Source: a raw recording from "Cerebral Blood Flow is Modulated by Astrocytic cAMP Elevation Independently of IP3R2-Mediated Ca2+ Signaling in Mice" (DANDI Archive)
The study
The authors ask whether raising cAMP in astrocytes, which wrap the brain's vessels, affects vessel diameter, and whether calcium release through IP3R2 is needed. bPAC, a bacterial enzyme making cAMP under blue light, is expressed in mouse cortical astrocytes by AAV.

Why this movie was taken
It is one of many recordings, from bPAC and control mice, and was not chosen for what it shows. It is an awake 12-week-old male with bPAC; the metadata lists an Itpr2 mutant strain, but the caption does not say whether this animal lacks IP3R2. Somatosensory cortex is seen from above by one-photon macroscope (not optically sectioned). Albumin-mScarlet labels plasma, so surface vessels are bright; cAMP and calcium are not shown. Left: fluorescence. Right: smoothed change from the first 14 s, -5% black to +5% white, mid-grey none. Bright lines along both walls mean widening, dark lines narrowing, one of each movement. Blue light: 14.2 to 15.2 s; its leak can dim all vessels then. The excerpt runs 0 to 89.4 s, 150 frames 0.6 s apart, each averaging three raw frames. Small sideways shifts were corrected and broad brightness changes divided out. Slow, even brightening may reflect background bleaching. Scale unknown.

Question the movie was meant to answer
Does vessel diameter change after the blue-light pulse, and if so which vessels, in which direction and when?

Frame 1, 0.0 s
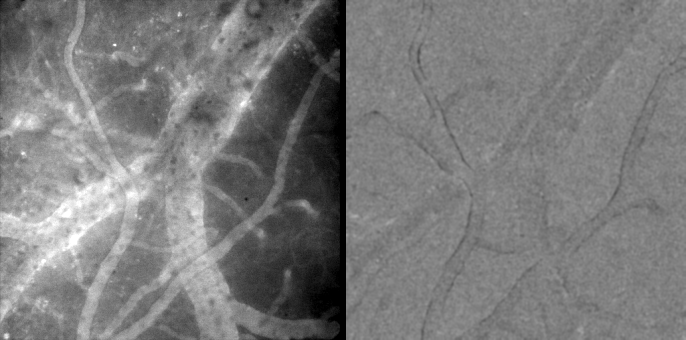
The brain's surface circulation is at rest before stimulation, and albumin-mScarlet in the plasma outlines each lumen. The slender, even-calibre vessels that cross over the broad trunk are probably pial arterioles. The trunk, with its wide side branch, is probably a vein, and the hazy, bright diagonal bands may be dural vessels above the cortex, though without optical sectioning their depth is uncertain.

Smooth muscle around arterioles sets their diameter and so local blood flow; veins have little muscle and change calibre mostly passively. Astrocyte endfeet wrap vessels inside the cortex and border the surface beneath the pial ones, and in other work their signals have been linked to both dilation and constriction. Blue light will make bPAC raise cAMP in these astrocytes, testing whether that alone shifts vessel tone. Whether this animal has IP3R2 is not stated.

The arterioles are already slightly narrower than their average over the first 14 s: dark lines follow both walls of the upper-left arteriole, and the long one on the opposite side is darker along one wall than the other, so some sideways movement may contribute there. The broad trunk's walls are almost unmarked. This selective difference probably reflects spontaneous vasomotion or arousal in an awake mouse, so any later response must exceed such fluctuations.

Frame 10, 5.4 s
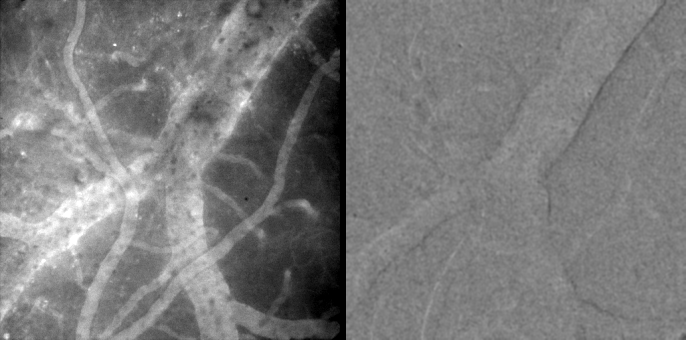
Before any blue light, the arterioles waver around their resting calibre without settling into a trend. The dark wall lines fade by 1.2 s, partly return at 1.8 to 2.4 s, give way to faint bright ones by 3.6 s, and reappear along the upper-left arteriole at 4.8 s before largely reversing one frame later. Smooth-muscle vasomotion usually cycles over roughly ten seconds, so reversal within 0.6 s fits undersampled arterial pulsation or breathing better; my earlier suggestion of vasomotion now looks weaker.

The broad diagonal vessels, possibly dural, go from slightly dim at 1.2 to 2.4 s to slightly bright at 5.4 s, when a sharp dark line marks one border and continues onto the same side of the trunk. A much fainter dark line lies on parts of the opposite border and the trunk is about 1% narrower, so slight venous narrowing may be starting, with displacement making one side stronger. In awake mice, body movement can shift brain against dura and alter venous filling, so this should not count as a cAMP response.

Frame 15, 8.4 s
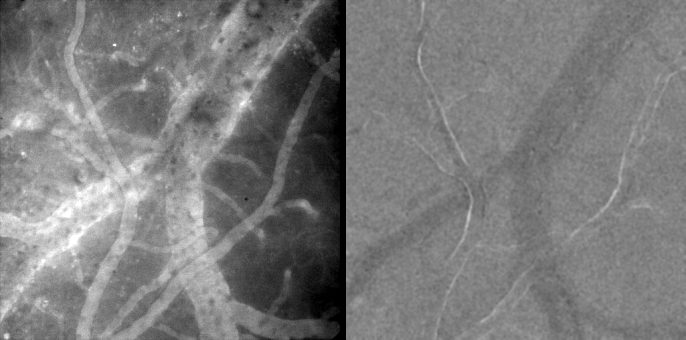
Still before blue light, the arterioles widen briefly, by about 5% on average: at 6.0 to 6.6 s paired bright lines run along both walls of the long arterioles and some side branches. The lines fade at 7.2 s, and darker, uneven ones appear at 7.8 s. Smooth muscle rarely relaxes and re-contracts this fast, so undersampled pulsation or breathing remains more likely than a change in tone. At 8.4 s bright lines return, mostly along one wall of the upper-left arteriole, which pairs bright with dark where it crosses the broad vessels, so movement contributes there.

The broad vessels follow a different course. They brighten with dark borders on both sides at 6.0 to 6.6 s while the trunk narrows by nearly 2%, so the narrowing that began at 5.4 s looks real and accompanies the arteriolar widening. By 8.4 s the veins regain their width and their lumens, including the trunk, are dimmer throughout. A brief pressure change during body movement could squeeze the veins and drive out red cells, leaving less haemoglobin to absorb the plasma signal, though a focus shift could contribute.

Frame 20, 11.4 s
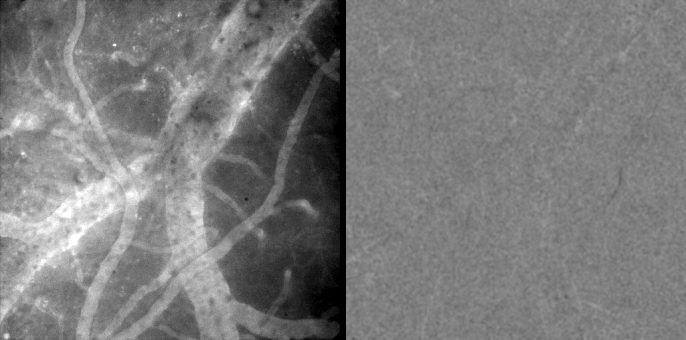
The circulation settles close to its average state shortly before the blue light, after one more brief fluctuation. At 9.0 s the long arterioles are slightly wide, with faint bright lines along both walls, so the 8.4 s pattern probably contained some real widening as well as movement. The lines almost vanish at 9.6 s, and dark ones follow the left arteriole at 10.2 s, stronger along one wall. By 10.8 to 11.4 s little remains. Such quick reversals still fit pulsation and movement better than a change in smooth-muscle tone.

The trunk and broad diagonal vessels remain dim at 9.0 s, then recover mostly by 9.6 s and fully by 11.4 s, which fits a transient change in venous filling or focus. Arteriolar widening coincided with venous dimming here but with brightening of the broad vessels at 6.0 to 6.6 s, so the two are not consistently coupled. A cAMP response should outlast these fluctuations.

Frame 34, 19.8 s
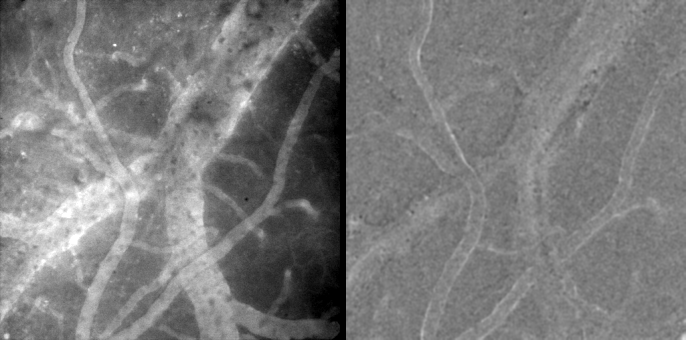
Blue light has now driven bPAC, but the arterioles show no lasting calibre change for the first few seconds. They are already wavering: all are about 5% narrow at 12.0 s, before the pulse. Dark walls and dimmed vessels at 14.4 s fall within the pulse, so light leak could account for some of that apparent narrowing. Arteriolar walls brighten at 15.0 to 15.6 s, darken at 16.2 to 16.8 s and nearly match baseline at 18.6 s.

At 19.8 s the arterioles are about 5% wider together, with paired bright lines on both long arterioles and several side branches, which displacement alone would not produce. Smooth muscle may be starting to relax in response to astrocyte signals downstream of cAMP, but the widening at 6.0 to 6.6 s occurred without light, so this must persist to count.

One thin coiled end of a left side branch fills abruptly with plasma signal at 12.6 s and again at 15.0 to 15.6 s, probably as red cells thin out or briefly stop entering it; the first filling precedes the light. The veins brighten at 15.6 to 16.2 s, return to baseline, then brighten again from 18.6 s, suggesting altered filling, plasma content or background more than dilation.

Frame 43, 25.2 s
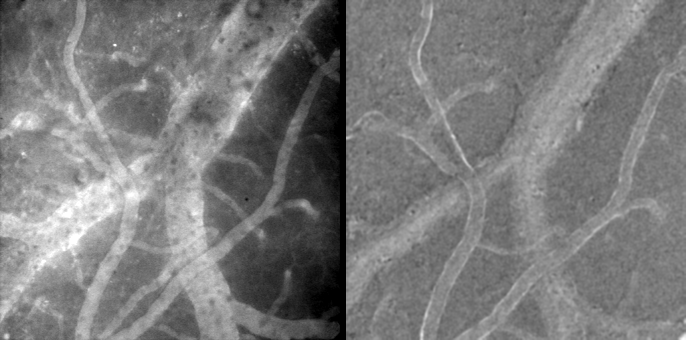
The arterioles now appear to be dilating, about 5 to 10 s after the light, although the quick wavering continues on top. Their wall lines weaken at 20.4 s, strengthen at 22.8 to 23.4 s, nearly vanish along much of the network at 24.0 s, then return at 25.2 s at their clearest so far, paired along both long arterioles and several side branches. Unlike before the light, the low points sampled here return towards baseline without dark walls, so the average calibre has probably shifted upward while pulsation persists. The upper-left arteriole keeps one stronger wall line, so some displacement may add to its widening.

Smooth muscle is probably relaxing gradually, and the delay would fit an astrocyte-derived signal downstream of cAMP. Arousal or a direct effect of blue light on vessels could also do this.

The trunk and diagonal vessels brighten further inside without clear paired wall lines, so venous dilation remains unsupported.

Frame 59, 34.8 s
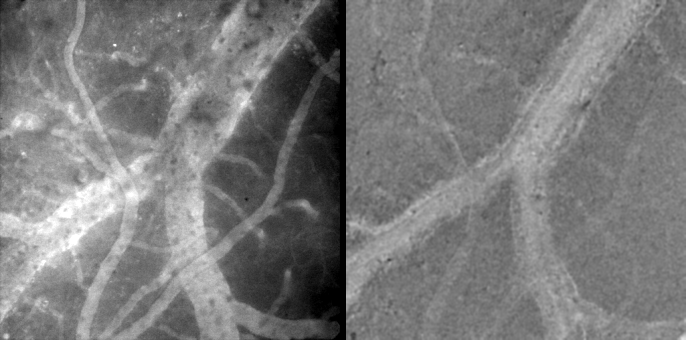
The arterioles reach their fullest dilation so far, about 9% wider on average at 28.2 and 30.0 s, and then waver at a lower level without settling. Paired wall lines persist along the right arteriole and several side branches at 27.0 to 30.6 s, nearly vanish at 31.2 s, return at 32.4 s, and almost disappear again at 34.8 s. Since widening came back after the first of these dips, 34.8 s may be another low point of the same fast rhythm; smooth muscle has probably regained some tone but not all. Widening that lasts several seconds across branches exceeds the pre-light wavering. It fits smooth muscle relaxed by an astrocyte signal, but a passing arousal could look similar. The upper-left arteriole moves mostly at one wall, so displacement adds there.

The draining vessels behave oppositely at first. The trunk is nearly 2% narrower from 25.8 to 27.6 s, the diagonal vessels show dark lines along both borders at 27.6 s, and their lumens are bright. They then regain width and dim by 30.0 s, and brighten again by 34.2 to 34.8 s with faint bright lines along parts of their borders. A brief squeeze from body movement could explain the narrowing, with refocusing as an alternative.

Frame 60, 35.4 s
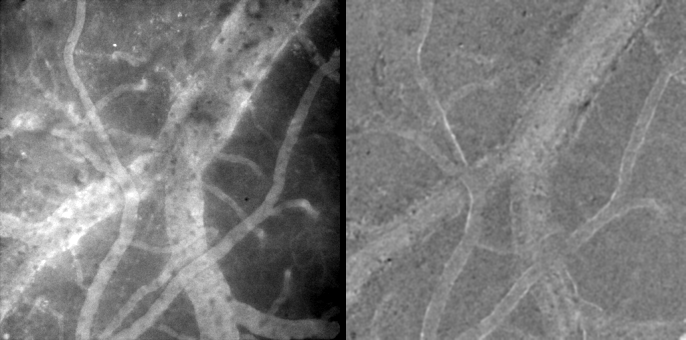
The arterioles are about 5% wider again within 0.6 s of looking almost at rest, so 34.8 s caught a low point of the fast wavering and the dilation has not ended. Paired bright lines return along the right arteriole, its lower course and several side branches, which fits true widening across the network. The left arteriole's strongest line follows one wall at a time, without a clear dark partner opposite, suggesting uneven widening with some local displacement. Smooth muscle is unlikely to change tone this quickly in every branch at once, so a pulsatile or breathing-related swing probably rides on a residual dilation. Whether that tone change is still downstream of cAMP needs later frames.

The diagonal vessels and trunk dim as the arterioles widen, and a dark line marks one border of the upper diagonal vessel. The trunk's width hardly changes. That speed and asymmetry favour shifting filling, focus or position over venous distension.

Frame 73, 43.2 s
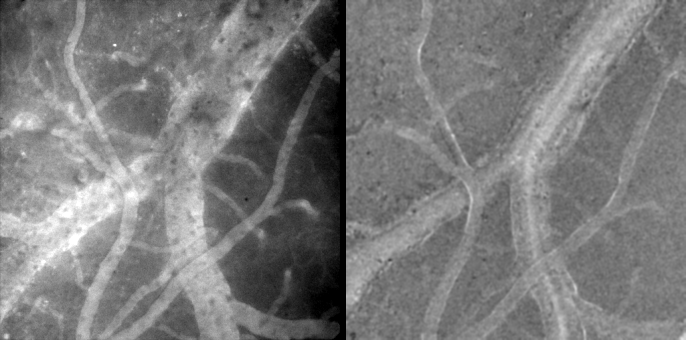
The arterioles are still dilated more than 20 s after the light, by about 7% on average from 36.0 to 40.8 s and close to 9% at 37.2 s, nearly as wide as at 28.2 to 30.0 s. The low points in this stretch stay above resting calibre, so smooth muscle is holding a reduced tone beneath the fast rhythm. Widening then weakens to about 3% at 41.4 to 42.0 s, but rises to 7% at 42.6 s and is near 4% at 43.2 s. Tone may be starting to recover, although a single low frame cannot show it. Upper-left wall lines remain one-sided, so displacement contributes there.

The veins change differently. Plasma signal is brightest along a central streak that runs down the upper diagonal vessel, round the bend and along the trunk. Such continuity suggests these are one draining vein, weakening my dural reading for that segment. The streak could be a plasma-richer stream from one tributary, since such streams often run in parallel, but a vessel's deepest part also gains most contrast as background fades around it. The trunk has faint bright border lines, but its widening remains unproven.

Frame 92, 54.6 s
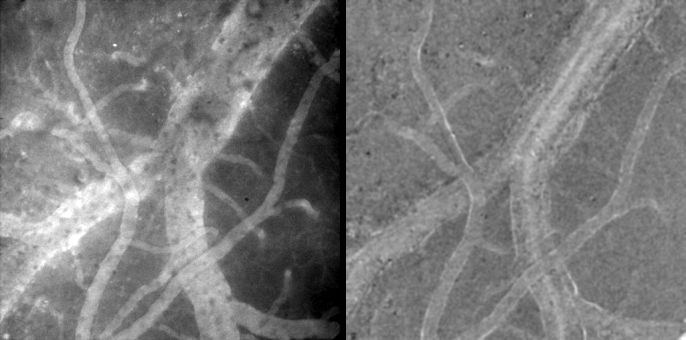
The arterioles partly regain tone about 30 s after the light, but they swing widely and have not settled at rest. They narrow to 2% below their pre-light average at 45.6 to 46.2 s, widen to nearly 6% at 47.4 s, fall back to rest at 48.6 to 49.2 s, and widen again to about 5% at 49.8 s. From 49.8 to 54.6 s most frames lie above resting calibre, with paired lines along the right arteriole and the lower left one, so average widening is roughly 3 to 4%, about half of that at 36 to 41 s. The near-rest frames are troughs of the fast rhythm. A decaying astrocyte effect, slow vasomotion or arousal could each hold this residual widening. The left arteriole's upper course still brightens mostly along one wall, so some displacement remains likely there.

The draining vein does not share these swings. Its central streak persists and by 54.6 s appears as several parallel strands, as streams from different tributaries might. Faint bright lines stay along parts of the trunk's borders, and the trunk measures about 1% wider in most frames, so slight, slow passive distension is plausible, although drift or background bleaching could contribute.

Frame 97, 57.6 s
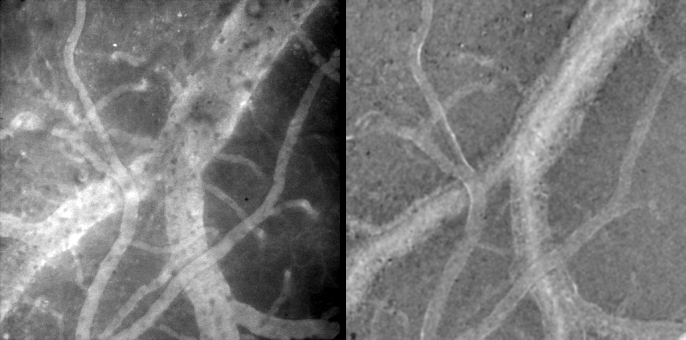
The arterioles keep swinging around a calibre that is still slightly above rest about 40 s after the light. Their wall lines fade from 54.6 s and are almost gone by 55.8 s, when a dark line follows just one wall of the right arteriole and average width is about 1% below rest. Paired lines reappear at 57.0 s, about 5% wide, on both long arterioles and the left side branches, and soften only a little by 57.6 s. Smooth muscle would hardly lose and regain tone this quickly, so the swing itself is probably pulsation or breathing; tone is better judged from its average, which has fallen but not returned fully to rest.

The draining vein's separate strands blend into a broader bright core at 57.6 s, and the lower diagonal vessel is brighter too, while the trunk becomes about 1% narrower and its border lines fade. The vein therefore seems to be losing width as it brightens. Pressure on it during body movement could push out red cells and do this, although focus could contribute; passive distension is not supported here.

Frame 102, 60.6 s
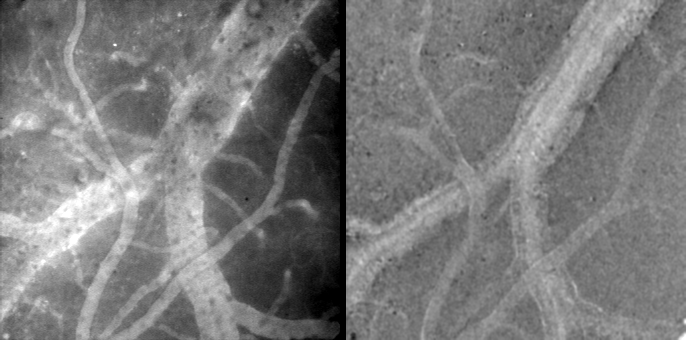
The arterioles swing through one more brief widening: wall lines are faint at 58.2 s, paired along both long arterioles and several side branches at 59.4 s, about 7% above rest, and nearly gone by 60.6 s. The previous widening came at 57.0 s, so this roughly 2.4 s rhythm, much like the one before the light, suggests breathing or undersampled heartbeat more than smooth muscle changing tone. The low points return to about baseline without the dark walls seen before the light, so average calibre is probably still slightly raised. The left arteriole's strongest line still follows one wall, so displacement contributes.

The draining vein is brightest and slightly narrowed at 58.2 s, with a dark line along one border of the upper diagonal vessel and a fainter one opposite. It dims as the arterioles reach their widest at 59.4 s and stays slightly narrow to 60.6 s. Since the vein narrows about a second before the arterioles widen, arterial expansion is unlikely to be what squeezes it. In awake mice, locomotion lowers haemoglobin in large draining and meningeal veins before the cortical vessels fill (PMC11931294), and a movement here could do the same, though a focus shift remains possible.

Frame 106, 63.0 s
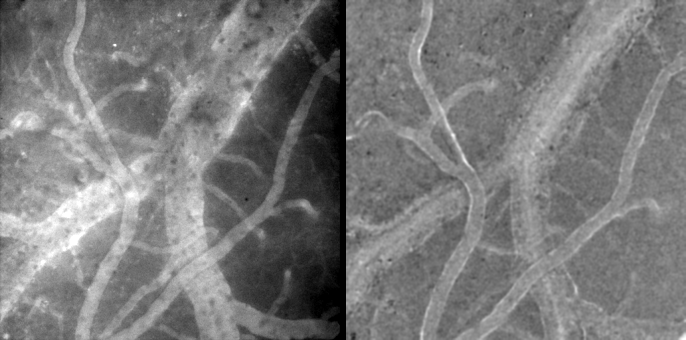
The arterioles widen again by 63.0 s, about 48 s after the light, to roughly 8% above rest, with paired wall lines along both long arterioles and several side branches. The right arteriole still wavers on the way, faintly wide at 61.2 s and weaker at 61.8 s, but the left one changes more steadily, its strongest wall lines building from 61.2 s. This could be smooth muscle relaxing again beneath the fast pulsation, through slow vasomotion or arousal; a link to the earlier cAMP pulse is uncertain so late, and persistence will decide.

The left arteriole's brightest line switches to the opposite wall at its bend, so a purely sideways shift cannot explain it; slight lengthwise displacement or a changing bend probably adds to widening.

The draining vein does the reverse of what displacement by the arterioles would predict. It is about 2% narrow and bright at 61.8 s, then regains its width and dims as the arterioles widen at 63.0 s. Venous pressure released after a body movement could let it refill with red cells, although a shared focus change remains possible.

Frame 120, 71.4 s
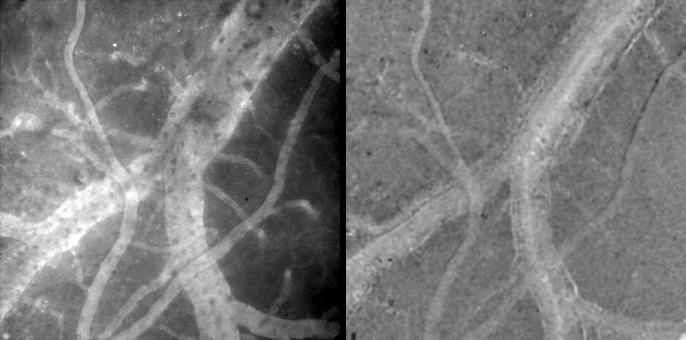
The arterioles stay slightly wide on average until about 69 s and then return to resting calibre, roughly 55 s after the light. Paired wall lines are nearly gone at 64.2 s, return clearly at 64.8 to 65.4 s, about 7% above rest, vanish at 66.6 s, and return more weakly up to 68.4 s. At 69.6 s the arterioles are narrower than rest for the first time since 46 s, and at 71.4 s they are about 4% narrow, with the clearest dark line along one wall of the right arteriole, so displacement adds to real narrowing. The fast rhythm continues throughout, but the level beneath it falls, which fits smooth muscle regaining its tone.

The coiled end of the left side branch fills with plasma signal again at 66.0 to 67.2 s, as it did before and during the light, so such red-cell-poor filling recurs without a clear tie to the stimulus.

The draining vein keeps its bright core, strongest at 71.4 s. Below its bend, the trunk shows thin bright lines on both borders, but its measured width is within 1% of rest. The upper diagonal segment has bright and dark lines along one border, so slow tissue drift or focus change is as likely as passive distension.

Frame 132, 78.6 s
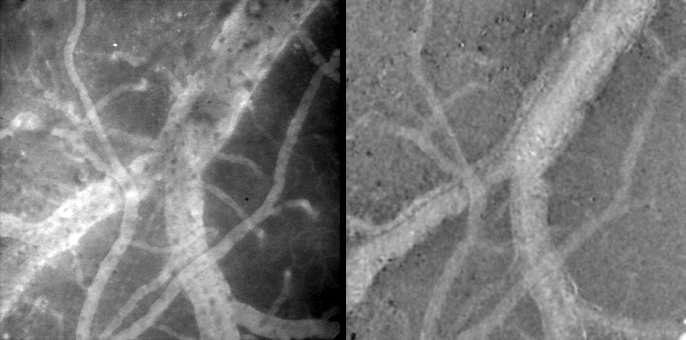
The arterioles run slightly narrower than their pre-light average about a minute after the light, so the dilation that followed bPAC activation has ended. They are about 2% wide at 72.6 to 73.2 s, then narrow in every sampled frame from 73.8 to 78.0 s, by 2 to 3% on average and about 5% at 77.4 s. Dark lines lie along parts of both walls of the left arteriole, though mostly one wall of the right one, so displacement adds there. The deepest lows match those before the light, but lasting several seconds they suggest a modest rise in smooth-muscle tone, perhaps an undershoot or slow vasomotion; nothing here shows what drives it.

At 78.6 s the draining vein brightens across its width as its strands blend, while dark lines appear along borders of the diagonal vessels and the trunk becomes about 1% narrower. This repeats the earlier pattern of narrowing with brightening and fits brief compression that expels red cells, or a focus change, better than dilation. The arterioles return near rest in the same frame.

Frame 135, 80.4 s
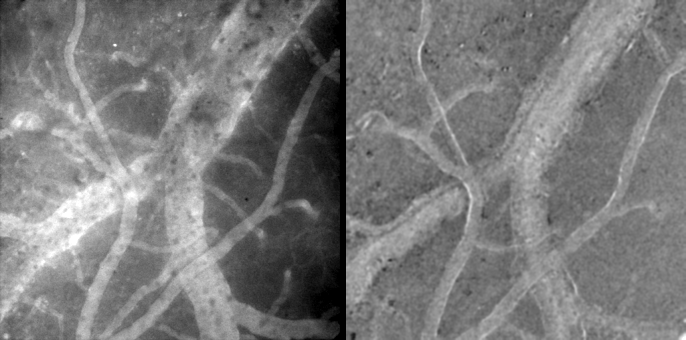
The arterioles widen again about 65 s after the light, over roughly a second, from 3% below rest to 5% above it. The right arteriole still has a dark line along one wall at 79.2 s; bright lines then build from 79.8 s and by 80.4 s mark its walls unevenly and trace several side branches. On the left arteriole the line is strongest on one wall above the crossing and on the opposite wall below it, and its upper course is hardly wider, so much of the change there is a slight shift or changing bend. One rise this fast could be pulsation or breathing, or a brief smooth-muscle relaxation to arousal; it does not show that the cAMP response has returned unless it persists.

The draining vein reaches its narrowest first: the trunk is about 2 to 2.5% narrow at 79.2 to 79.8 s, with a short dark line on one border and a bright lumen. It then dims and starts to widen as the arterioles expand. Venous narrowing that leads arteriolar widening points to a movement or pressure change acting on the vein, not to blood displaced by the arterioles, though focus could contribute.

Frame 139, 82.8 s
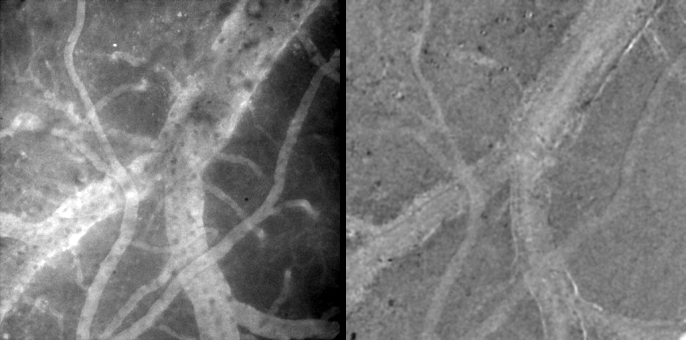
The arterioles do not sustain the widening seen at 80.4 s, which supports the view that the dilation after bPAC activation has ended. Their wall lines weaken by 81.0 to 81.6 s, when average calibre is back at rest, return faintly at 82.2 s, mainly as 3 to 4% widening of the right arteriole, and are nearly gone at 82.8 s, when a thin dark line follows mainly one wall of that vessel. Falling and wavering within a second or two again fits pulsation, breathing or small displacement better than a lasting change in smooth-muscle tone. The lumens stay slightly brighter than the tissue without wall lines, so plasma signal or background has probably drifted.

The draining vein regains its width over the same seconds, from almost 2% narrow at 80.4 s to resting width by 82.2 s, and dims. The thin bright lines on parts of the trunk's borders at 82.8 s therefore mark recovery from narrowing more than new distension. The upper diagonal segment has adjacent bright and dark lines along one border, pointing to displacement or refocusing that could also affect the trunk. Venous dilation remains unproven.

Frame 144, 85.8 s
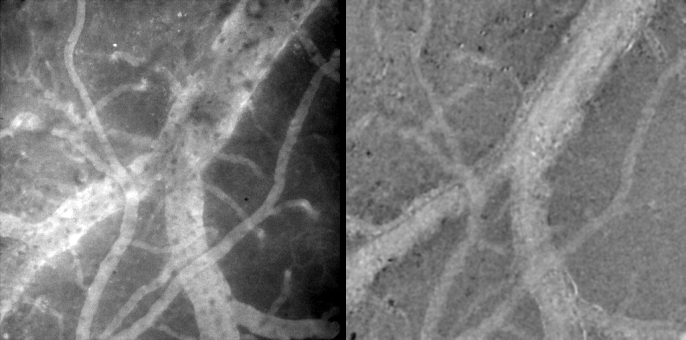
The arterioles stay near or slightly below resting calibre about 70 s after the light, with no sign that the dilation has returned. They are 2 to 3% narrow at 83.4 s, near rest at 84.0 s, about 4% narrow at 85.2 s and back at rest by 85.8 s, the same fast wavering as before the light. A thin dark line follows mainly one wall of the right arteriole in the low frames, so small displacements add to it.

The draining vein keeps its bright core until 85.2 s, then brightens across its width at 85.8 s as its strands blend, much as at 78.6 s. The trunk loses more than 1% of its width from 84.6 to 85.8 s and the diagonal vessels darken along their borders, so the vein is again narrowing as it brightens. Compression during a body movement, with red cells squeezed out, fits this better than dilation; a focus shift is the main alternative. Background bleaching could explain the slow drift of the lumens but not this quick step. The thin lines bordering the upper trunk fade with it, so passive distension is not supported.

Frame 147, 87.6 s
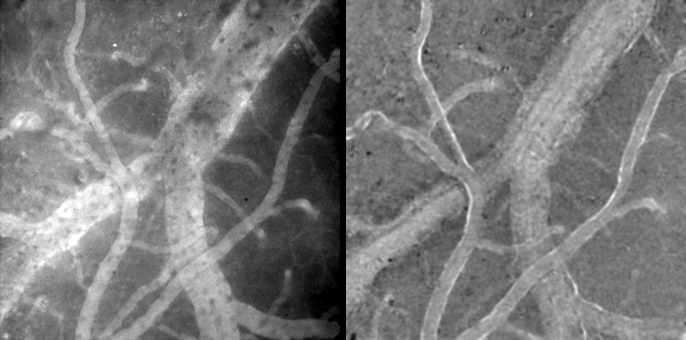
The arterioles widen together about 72 s after the light, and this rise is larger and more orderly than the recent wavering: roughly 4% at 86.4 s, 8% at 87.0 s and 9 to 10% at 87.6 s. Wall lines are paired along the right arteriole and reach several side branches on both sides. The upper-left arteriole gains only about 3%, its line much stronger on one wall, so a shift accounts for much of its change.

A steady rise over nearly 2 s could be real smooth muscle relaxation. In other work on awake mice, pial arterioles begin dilating about 0.6 s after locomotion starts (PMC7556878), so my earlier notes dismissed fast relaxation too firmly. A spontaneous dilation of this kind is probably likelier than a late cAMP effect, since calibre had already returned to rest, but breathing or pulsation remains possible.

The draining vein is still slightly narrow and bright at 86.4 s, and it regains width and dims a little as the arterioles widen. The vein changed first, at 85.8 s, which fits a body movement that compresses it just before arterioles dilate, though no behaviour is recorded and a focus shift could contribute.

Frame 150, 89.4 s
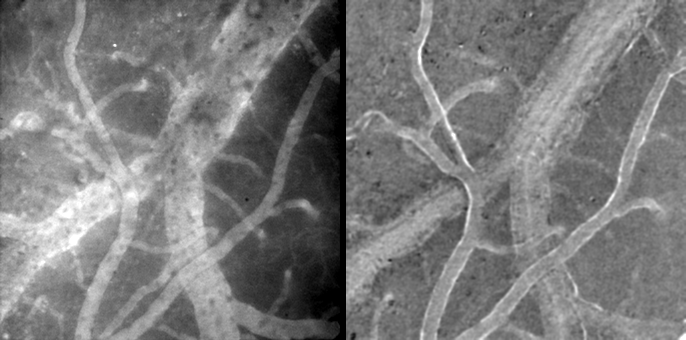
The arterioles keep widening until the excerpt ends about 74 s after the light, so smooth muscle is probably truly relaxing. The paired wall lines present at 87.6 s persist in every frame and are stronger along the right arteriole and several side branches by 88.8 to 89.4 s, when average widening is about 12% and parts of the right arteriole reach 15 to 17%. About 3 s without a low point makes breathing or pulsation alone less likely. The upper-left arteriole is only about 3% wider, with its line on one wall and switching at the crossing, so displacement dominates there.

Spontaneous vasomotion or arousal could explain this late dilation, and a delayed astrocyte effect cannot be excluded. The first episode began about 5 s after the light, was strongest until about 27 s after it and faded over some 55 s; it fits a cAMP-driven response better, but this one recording cannot prove it.

The trunk shows a central plasma streak and thin border lines at 88.8 to 89.4 s, and its width rises from slightly narrow to about 1% above rest. Slight passive distension as inflow rises is possible, though drift or bleaching could contribute.

